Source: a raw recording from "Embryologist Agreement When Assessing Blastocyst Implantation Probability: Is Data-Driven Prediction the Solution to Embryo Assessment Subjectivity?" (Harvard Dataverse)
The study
The collection was made to examine how embryologists, and a data-driven model, grade videos of human IVF embryos for implantation probability. There are no treatment or control groups. The grade and outcome of this embryo are not given.

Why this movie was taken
It is one routine recording of the collection, not chosen for what it shows, and may be uneventful. One living human IVF embryo lies in a round microwell of a time-lapse incubator (EmbryoScope-type, inferred). Grey is label-free transmitted light at one focal plane; there is no fluorescent marker. The large ring is the wall of the well. Single panel, 551 frames about 15.2 min apart (slightly uneven), from 1.1 h to 140.3 h on the instrument's clock; frame 100 = 26.2 h, 200 = 51.8 h, 300 = 76.9 h, 400 = 102.1 h, 500 = 127.6 h. Clock zero is not stated (inferred: insemination). Insemination method and culture conditions are unknown; no stimulus is recorded. Pixel size is unknown. Limits: compressed source, shrunk to 360 px, corner labels blanked, fixed contrast, no registration. Abrupt whole-field changes of position, focus or brightness are probably instrumental.

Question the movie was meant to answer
How does this embryo's appearance change over the recording, when do changes occur, and what could an observer use to grade it?

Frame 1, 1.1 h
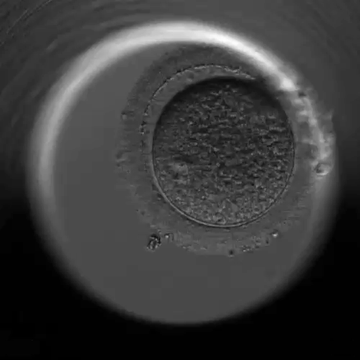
The system is a single human egg cell, probably a newly inseminated zygote, that will run its early development on stored maternal supplies. The granular cell fills most of a thick glycoprotein shell, the zona pellucida, and a crescent of perivitelline space separates them along one side. A few clumps on the zona's outer face are probably leftover cumulus cells. An egg so nearly stripped at 1.1 h would fit sperm injection, but the method is not recorded.

Normally, the sperm sets off calcium oscillations that make the egg finish meiosis, expel a second polar body and form two pronuclei. Maternal RNA and protein then drive the first cleavages, and the embryo's own genome takes over mainly around the four- to eight-cell stage. Later the cells compact, and an outer trophectoderm pumps fluid to form a blastocyst around an inner cell mass. No treatment is recorded for this embryo, so the timing and evenness of these steps are what an observer could grade.

At present the cell is undivided, with a smooth, round cortex and evenly granular cytoplasm. I can identify neither pronuclei nor a polar body. Missing pronuclei are expected this early, while a polar body could lie outside the focal plane, so fertilization is not yet demonstrated.

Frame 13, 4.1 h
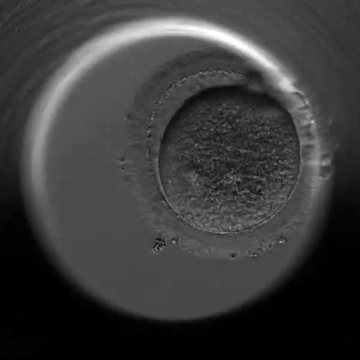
The egg stays a single cell through these three hours, at the age when meiosis should finish, but the movie does not show that step. In other injected human eggs, the second polar body usually emerges about two to four hours after insemination, when an off-centre spindle and a contractile actomyosin ring pinch off one chromosome set. The only candidate here is a blurred dark patch next to the well wall. It is already present by 1.4 h, grows clearer as the embryo settles away from the bright wall, and lies across the zona's inner edge rather than clearly inside the perivitelline space. That timing and place suit a shadow, material on or in the zona, or the older first polar body better than a newly expelled second one. I see no pinching furrow.

The granular cytoplasm looks more concentrated toward the interior, leaving a smoother margin on the side away from the wall. That probably reflects early cytoskeletal rearrangement, although a small focus shift could contribute. The perivitelline gap barely widens. Still no pronuclei are identifiable, which is normal at 4.1 h, so fertilization remains unproven.

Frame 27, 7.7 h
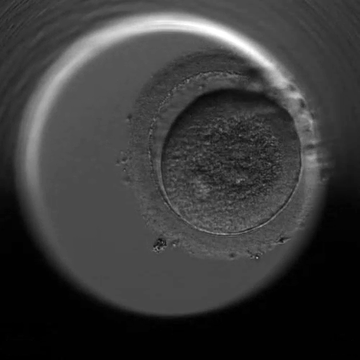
The zygote is probably sorting its cytoplasm for pronuclear formation. Between about 4.6 and 6.4 h its coarse granules withdraw from the cortex, including the side facing the well wall, where they had still reached the edge at 4.1 h. They leave a dense, slightly off-centre core inside a smoother rim, which then changes little up to 7.7 h. In other human zygotes, microtubules growing from the sperm-derived centrosome draw mitochondria and other organelles inward as the pronuclei assemble and meet, and the resulting cortical halo is read as a marker of that transport [PMC8620661]. The zona's texture also shifts, so focus may contribute, but the gradual spread of the clearing favours real movement of granules.

The cell shrinks at most slightly within its shell. The dark patch at the zona's inner edge stays put, so it adds nothing about meiosis. A pale area persists low in the cytoplasm, but it lacks a nuclear outline or nucleoli, so I cannot call it a pronucleus. Fertilization looks more likely because of the halo, yet remains unconfirmed.

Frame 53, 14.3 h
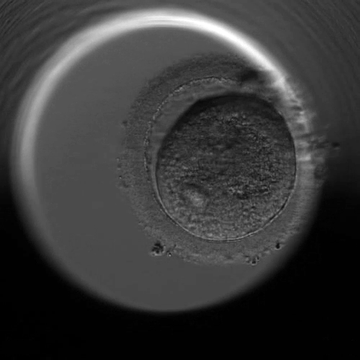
The zygote is probably at the pronuclear stage, copying its DNA before the first mitosis. It stays undivided, as expected at 14.3 h. From about 10 h its dense granular core loosens, and a smoother patch opens in the middle with coarse granules around it; at about 12.5 h a short dark arc caps this patch. In other zygotes, pronuclei held centrally by microtubules displace organelles in this way, so one or two may lie here outside the focal plane. I see no complete nuclear outline or nucleoli, so this remains a guess.

Granules also extend back toward the cortex beside the well wall, and by 13.2 to 14.3 h the smooth rim there is much narrower. Organelles are probably redistributing as the halo ends, but much of the change arrives at about 12 h, when the whole embryo shifts or rolls slightly in its well, so a new viewing angle may exaggerate it.

The pale area low in the cytoplasm sharpens into a small oval with a dark edge, yet keeps its place. Its small size and fixed, off-centre position suit a vacuole or refractile inclusion better than a pronucleus. Fertilization is still unproven.

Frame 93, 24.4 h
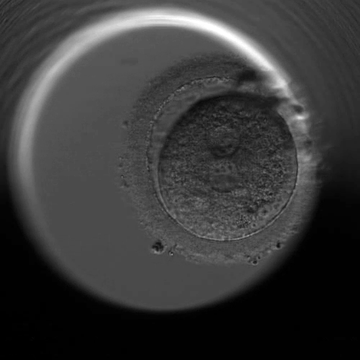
The zygote now holds two pronuclei, which makes normal fertilization very likely and supports the earlier guess that the smooth central patch was nuclear. Faint rounded outlines appear by about 16.3 to 17.3 h. From about 17.8 to 18.3 h the lower one contains several nucleolar precursor bodies, the compact stores from which nucleoli are later built, and by 21.1 h they are clear. At 24.4 h the two pronuclei lie almost end to end, and their visible bodies lie mostly on the sides facing each other. They may have existed earlier outside the focal plane, so I cannot time their formation.

In other human zygotes, dynein moving along microtubules gathers chromatin and these bodies at the pronuclear interface, near the centrosomes. That brings both parental genomes close to the forming spindle, and poor clustering there is linked to chromosome segregation errors. Such clustering is probably under way here, though changing focus could exaggerate it.

Neither pronucleus has broken down, so mitosis has not visibly begun. The pale inclusion low in the cytoplasm fades at about 18 h, perhaps by leaving focus.

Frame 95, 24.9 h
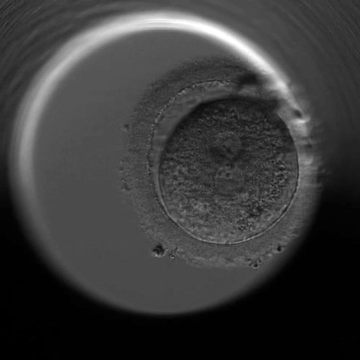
The zygote is at the end of its pronuclear stage, and both pronuclei are still whole. At 24.9 h the lower one keeps a rounded outline that is, if anything, sharper than at 24.6 h, with its nucleolar precursor bodies grouped on the side facing its partner. The upper one also keeps its outline, with dark bodies against the facing side. The curved shading that marked its lower border at 24.4 and 24.6 h looks more irregular, but the whole field shifts slightly at 24.9 h, so a different slice through the same intact nucleus explains the change.

The grouped bodies and close contact suit a zygote gathering both parental genomes at the interface before mitosis. In other zygotes, rising CDK1-cyclin B activity then condenses the chromosomes, dissolves the nucleolar bodies and takes apart lamins and nuclear pores, which frees both genomes for spindle capture. None of that is visible here: the nucleolar bodies persist, and the cell remains round with no cleavage furrow. Half an hour without structural change says only that mitosis has not visibly started.

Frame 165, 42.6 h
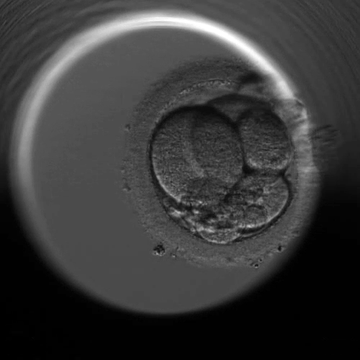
The embryo enters cleavage late and divides abnormally, breaking up the zygote in one step instead of into two equal cells. The pronuclei grow indistinct at 25.9 to 26.4 h and are gone by 26.7 h, as their envelopes break down. The zygote then stays whole for almost 5 h, longer than the two to three hours usual in normal zygotes. It is one cell at 31.5 h, but by 31.7 h furrows cut it deeply, and by 32.2 h at least three unequal lobes fill the zona. Some furrows then relax at about 33.0 to 33.5 h, and by 34.0 to 34.8 h three or more cells are separate again.

Instant cleavage into three or more cells suggests a multipolar spindle, which shares chromosomes unequally. In other human embryos such division gave cells with large chromosome losses [PMC5575028], and most arrested by day 3 [PMC11180787]. An unstable actomyosin cortex shedding cytoplasm could also contribute; neither spindle nor ploidy is visible.

From 35.0 to 36.8 h the lower cell breaks into smaller cells and fragments. Round inclusions in the smaller cells could be nuclei or vacuoles. By 42.6 h roughly four or five unequal cells press together, with fragments clustered on one side. Overlap makes the count uncertain. Late, direct, asymmetric cleavage with fragmentation would lower most grades.

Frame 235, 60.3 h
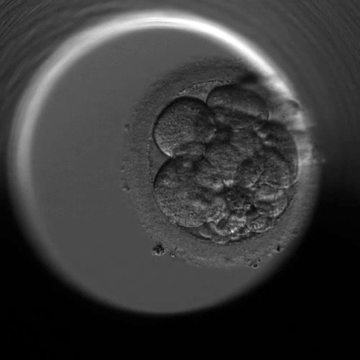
The embryo continues to cleave in uneven bursts separated by a pause. Between 42.6 and 45.6 h the largest cell gives way to a smaller one with another beneath it, so it probably divided. By 48.4 to 51.5 h several small profiles crowd the centre. From 51.5 to 57.3 h the arrangement barely changes, as expected if most cells are in interphase, copying DNA. By 60.3 h the large upper cell is smaller and rounder, with new outlines beside it and toward the centre, suggesting another round of division.

Perhaps eight or more cells now share the zona with a persistent fragment cluster, but overlap prevents a firm count and small cells cannot be told from large fragments. This number would suit the age, so the late start has not stopped cycling. Unequal sizes still suggest uneven partitioning of maternal stores and possibly chromosomes. In other human embryos, genome activation occurs around this stage, though nothing here reports it. Cell borders remain distinct, so compaction has not visibly begun.

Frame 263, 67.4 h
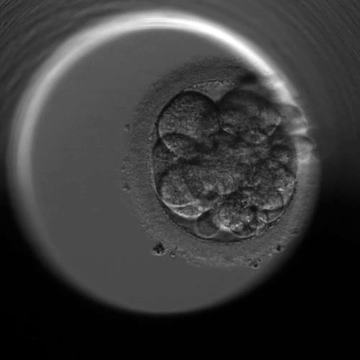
The embryo completes another burst of cleavage, then pauses. The large cell on the side facing the open well stays whole through 61.6 h, but by 62.6 h smaller, irregular profiles replace it. By 63.9 h these have settled into rounded cells, with a new outline tucked under its upper neighbour. That speed fits mitosis and cytokinesis, in which an actomyosin ring splits the cell, followed by daughters shifting to fill the space. Cells beside the well wall also rearrange by 63.9 h, perhaps after dividing, though overlap hides any furrow.

The upper large cell shows no clear division throughout, so the cycles remain asynchronous. From 63.9 to 67.4 h the layout changes little, consistent with most cells being back in interphase. Central borders look fainter by 67.4 h, which could be early E-cadherin-based adhesion or simply overlap and focus; the outer cells still bulge separately, so compaction is not established. Roughly ten or more cells may be present, but the persistent fragments prevent a reliable count.

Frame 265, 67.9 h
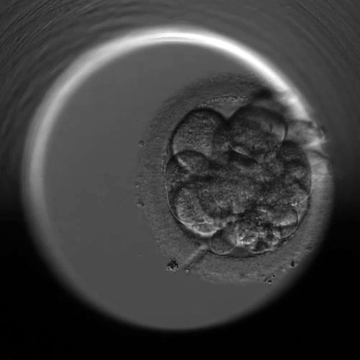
The zona pellucida has probably just been opened by laser-assisted hatching. At 67.7 h the shell is intact, but by 67.9 h a straight, narrow pale channel crosses its full thickness, ending beside a small rounded cell or fragment. Its abrupt appearance and even sides suggest focused heating that dissolved the glycoprotein matrix. Natural hatching is unlikely, since no blastocyst is pressing on the shell. The simultaneous field shift fits handling of the dish, although no procedure is recorded.

Clinics often make such an opening on day 3 so that trophectoderm can later herniate for biopsy or hatch more easily. The cells beside it show no obvious lysis, though milder heat damage would be invisible. Their overall arrangement persists. Altered outlines in the upper cells may reflect tilt or focus, so I see no clear new division or compaction. Any later escape here should not be credited to unaided hatching.

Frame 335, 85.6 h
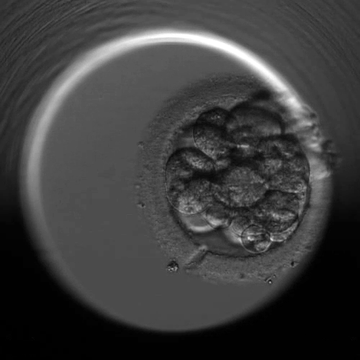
The embryo stays in cleavage, resting for hours between brief bursts of rearrangement, with no sign yet of compaction. In one burst, at 69.7 to 70.7 h, the upper cell nearer the well wall gives way to smaller, shifted profiles, probably by dividing. Its large neighbour on the open-well side loses its granular texture by 71.0 h, leaving a smooth, pale profile with a dark rim that lasts through 82.6 h. That profile then breaks up between 82.8 and 83.3 h, and two smaller granular profiles occupy part of its place through 85.6 h. Such speed after a 12 h pause suits a late division. The pale phase could reflect organelles drawn out of the focal plane, a large vacuole, or swelling of a dying cell, whose collapse would expose neighbours behind it. Laser damage is a weaker explanation, because the cell lies away from the opening.

Beside that opening, the small rounded body moves inward by 73.7 to 76.8 h, and by 85.6 h a wider fluid space separates the cells from the zona. Nothing has herniated through. Fragments persist as rounded bodies. Human embryos often compact at about 80 to 100 h, when E-cadherin adhesion and cortical actomyosin flatten the borders; here the cells still bulge separately, so the delay is not yet decisive.

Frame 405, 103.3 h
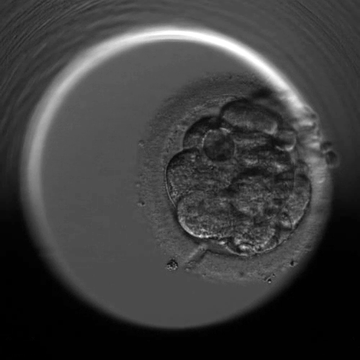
The embryo is attempting compaction, but only partly and unstably. From 85.6 to 94.5 h, borders between many central and lower cells fade into a broad, smooth-edged mass, while fragments gather outside it beside the well wall and near the laser opening. In other human embryos, actomyosin tension at the outer cortex, with E-cadherin adhesion, flattens contacts this way, and weakly contractile or abnormal cells can be left out. The upper cells stay bulged, suggesting that they have not joined. The two granular profiles on the open-well side share one round outline by about 87 h, so they may overlap, or their division may not have held.

By 96.0 to 100.3 h, separate lobes reappear on the open-well side, and at 103.3 h large ones still bulge there. Mitotic rounding or failing adhesion could explain this; focus may add to the changing borders, and I cannot identify a clear division.

Within the upper open-well cell, small clear bubbles appear by about 94 to 96 h. One smooth, round profile is distinct there by 99.8 h and grows over the next two hours to more than half the cell's width. It lies inside that cell's outline with a dark crescent of cytoplasm around it, so a vacuole is likelier than the embryo's own fluid cavity. No blastocoel is established, and nothing herniates. Late, incomplete compaction would lower the grade.

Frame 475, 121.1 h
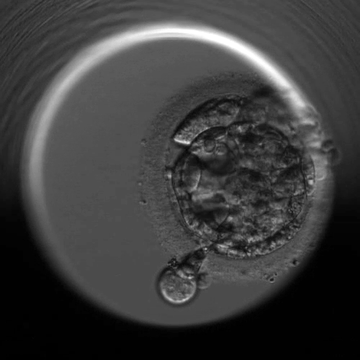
The embryo overcomes its poor start, forming a blastocyst that squeezes material through the laser opening and then collapses. By 106.4 h most cells join a compact mass, leaving a few cells and fragments outside it under the zona, and by 109.2 h flattened cells bound a small pale pocket. The pocket is a clear blastocoel by 111 h, shrinks briefly at 112.2 to 112.7 h, then regrows and nearly spans the shell by 116 to 118 h, so my earlier pessimism about compaction was too strong. In other blastocysts, Na⁺/K⁺-ATPase in the trophectoderm drives salt and water inward while tight junctions hold the fluid. Here the wall stretches thin, and a thick cell mass beside the well wall probably includes the inner cell mass.

From 115.3 to 116.8 h, pressure probably forces a tongue and then a rounded, necked body through the opening. It seems to come from the granular layer pressed between blastocyst and zona, so it is probably excluded cell material rather than trophectoderm.

Between 120.3 and 120.6 h the wall leaves the zona and the cavity shrinks sharply; so fast a loss suggests fluid leaking through failing junctions or actomyosin contraction. The body outside does not deflate with it. A granular wedge left against the zona is probably an excluded cell moulded during expansion; in other embryos, cells that miss compaction stay on the blastocyst's outer surface [PMC5575028].

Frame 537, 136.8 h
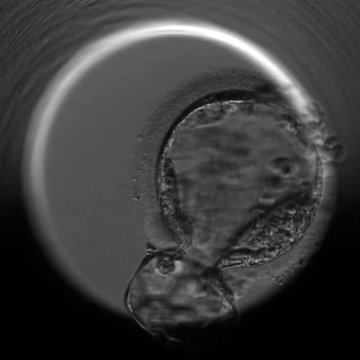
The blastocyst pulses repeatedly, then begins hatching through the laser opening. It refills until the cavity spans the shell at 124.4 to 125.2 h, collapses between 125.2 and 125.4 h to about three quarters of its former diameter, refills by 127.9 h and collapses again between 127.9 and 128.2 h. At 128.9 h the cells form a dense ball, with large cells left against the zona. By 131.4 h a wide blastocoel has returned. Collapse within minutes and recovery over about three hours suit a sudden leak or contraction, then slow pumping by a trophectoderm that can reseal. In other human blastocysts, spontaneous collapse goes with fewer euploid embryos and ongoing pregnancies, and its mechanism is unresolved [PMC10546075].

The small body outside barely changes through these cycles, suggesting extruded cell material rather than a fluid-filled hernia. From about 132.5 h a true sac of thin epithelium bulges out past it. The sac also pulses: it flattens at 133.0 h, grows until 134.8 h, crumples by 135.0 h, regrows, shrinks at 136.3 h and is large again at 136.8 h, while the inner cavity stays wide. Pressure probably drives this outflow, while the thick zona constricts the waist. A round cell inside slides along the wall toward the neck, and a similar one lies in the sac by 136.8 h, so the two spaces probably connect.

A granular mass, probably containing the inner cell mass, flattens along the wall beside the neck. Re-expansion and a visible mass would favour a higher grade, repeated collapse a lower one.

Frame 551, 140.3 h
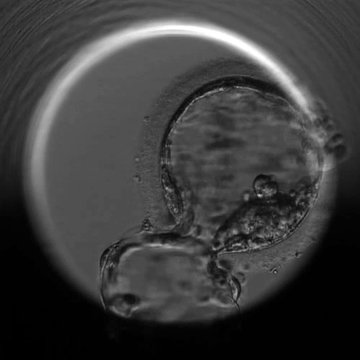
The blastocyst keeps hatching, and the trophectoderm outside the zona deflates once more before expanding beyond its earlier size. Between 137.3 and 137.6 h the sac shrinks and puckers within one interval, with rounded cells or the older extruded body showing at its outer edge. It unfolds unevenly from 137.8 to 138.6 h, is broad again by 139.0 h and is largest by 140.3 h. The cavity inside the zona stays wide throughout, so this is a local collapse, like the sac's earlier ones and unlike the whole-embryo collapses before hatching. A leak or actomyosin contraction in the unsupported wall could cause it, with the narrow neck limiting fluid loss from inside; ion-driven pumping and inflow through the neck probably refill it.

The probable inner cell mass looks thicker and less flattened, perhaps from contraction or tilt. A round cell or fragment on its cavity side becomes sharp from 139.0 h; it may be the blurred body seen earlier.

Recording ends with hatching incomplete. An observer could weigh late, direct, uneven and fragmented cleavage and repeated collapse against a re-expanding blastocyst with a visible cell mass and thin trophectoderm, but neither ploidy nor implantation is shown.

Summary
A human egg starts on maternal stores, combines two parental genomes, divides without growing, then builds a pumping epithelium around the future fetus. Here two pronuclei were outlined by about 17 h, making normal fertilization very likely, and vanished between 26.4 and 26.7 h. The zygote stayed whole until 31.5 h, then split directly into at least three unequal lobes by 32.2 h. By 36.8 h the zona held several unequal cells and fragments, and asynchronous divisions continued, giving perhaps ten or more cells by 67.4 h.

A straight channel, probably laser-made, crossed the zona between 67.7 and 67.9 h. Compaction began unstably from about 85.6 h, and most cells had joined by 106.4 h. A blastocoel was clear by 111 h, probably filled by ion-driven water transport across trophectoderm. After a brief dip near 112.5 h, the blastocyst collapsed abruptly at about 120.5, 125.3 and 128.1 h and re-expanded each time. Probable excluded cell material was squeezed through the channel at 115 to 117 h; a trophectoderm sac followed from about 132.5 h, and hatching was incomplete at 140.3 h.

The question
The movie answers partly. It clearly shows how the embryo's appearance changes and when: pronuclei (24.4 h), direct, uneven cleavage (31.5 to 36.8 h), fragmentation (60.3 h), incomplete compaction (103.3 h), repeated collapse (120 to 128 h), and a hatching blastocyst with a wide cavity, thin trophectoderm and a probable inner cell mass (140.3 h). An observer could grade down the late direct cleavage, since most human embryos that cleave instantly into three arrest by day 3 [PMC11180787], and the collapses, which go with lower euploidy and ongoing pregnancy rates [PMC10546075]. The later expansion and re-expansion would raise the grade. Hatching deserves caution because the opening was probably artificial. Single-plane overlap prevents firm cell counts, and inner-cell-mass quality is hard to judge. Without this embryo's grade, ploidy or outcome, the movie cannot show which feature predicts implantation.

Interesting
1. Several cells and fragments stayed outside the compact mass, and some remained against the zona at 121.1 to 128.9 h. The embryo may have excluded abnormal products of its direct first cleavage. In other human blastocysts, excluded cells often carried the chromosome losses expected from tripolar mitosis [PMC5575028]. Exclusion is fairly clear here; abnormality is a guess. Sequencing excluded cells, trophectoderm and inner cell mass separately would test it.

2. The sac outside the zona crumpled repeatedly, at about 133.0, 135.0, 136.3 and 137.6 h, while the inner cavity stayed wide. The narrow neck may partly isolate two fluid compartments, although they probably connect. The local collapses are clear; their cause is not. Fluorescent dextran, a myosin reporter and ouabain in donated embryos could separate leakage, contraction and pumping.

3. The probable inner cell mass lies beside the constricted neck at 140.3 h. Passage through it could deform or even split the mass, a proposed route to twinning. Mouse figure-eight hatching raised the risk of splitting [PMC4682972], but human blastocysts with a trapped inner cell mass gave no excess of twins [PMC5760060]. Proximity is visible here; splitting is not. Longer three-dimensional imaging with varied opening sizes, then lineage staining, would test it.

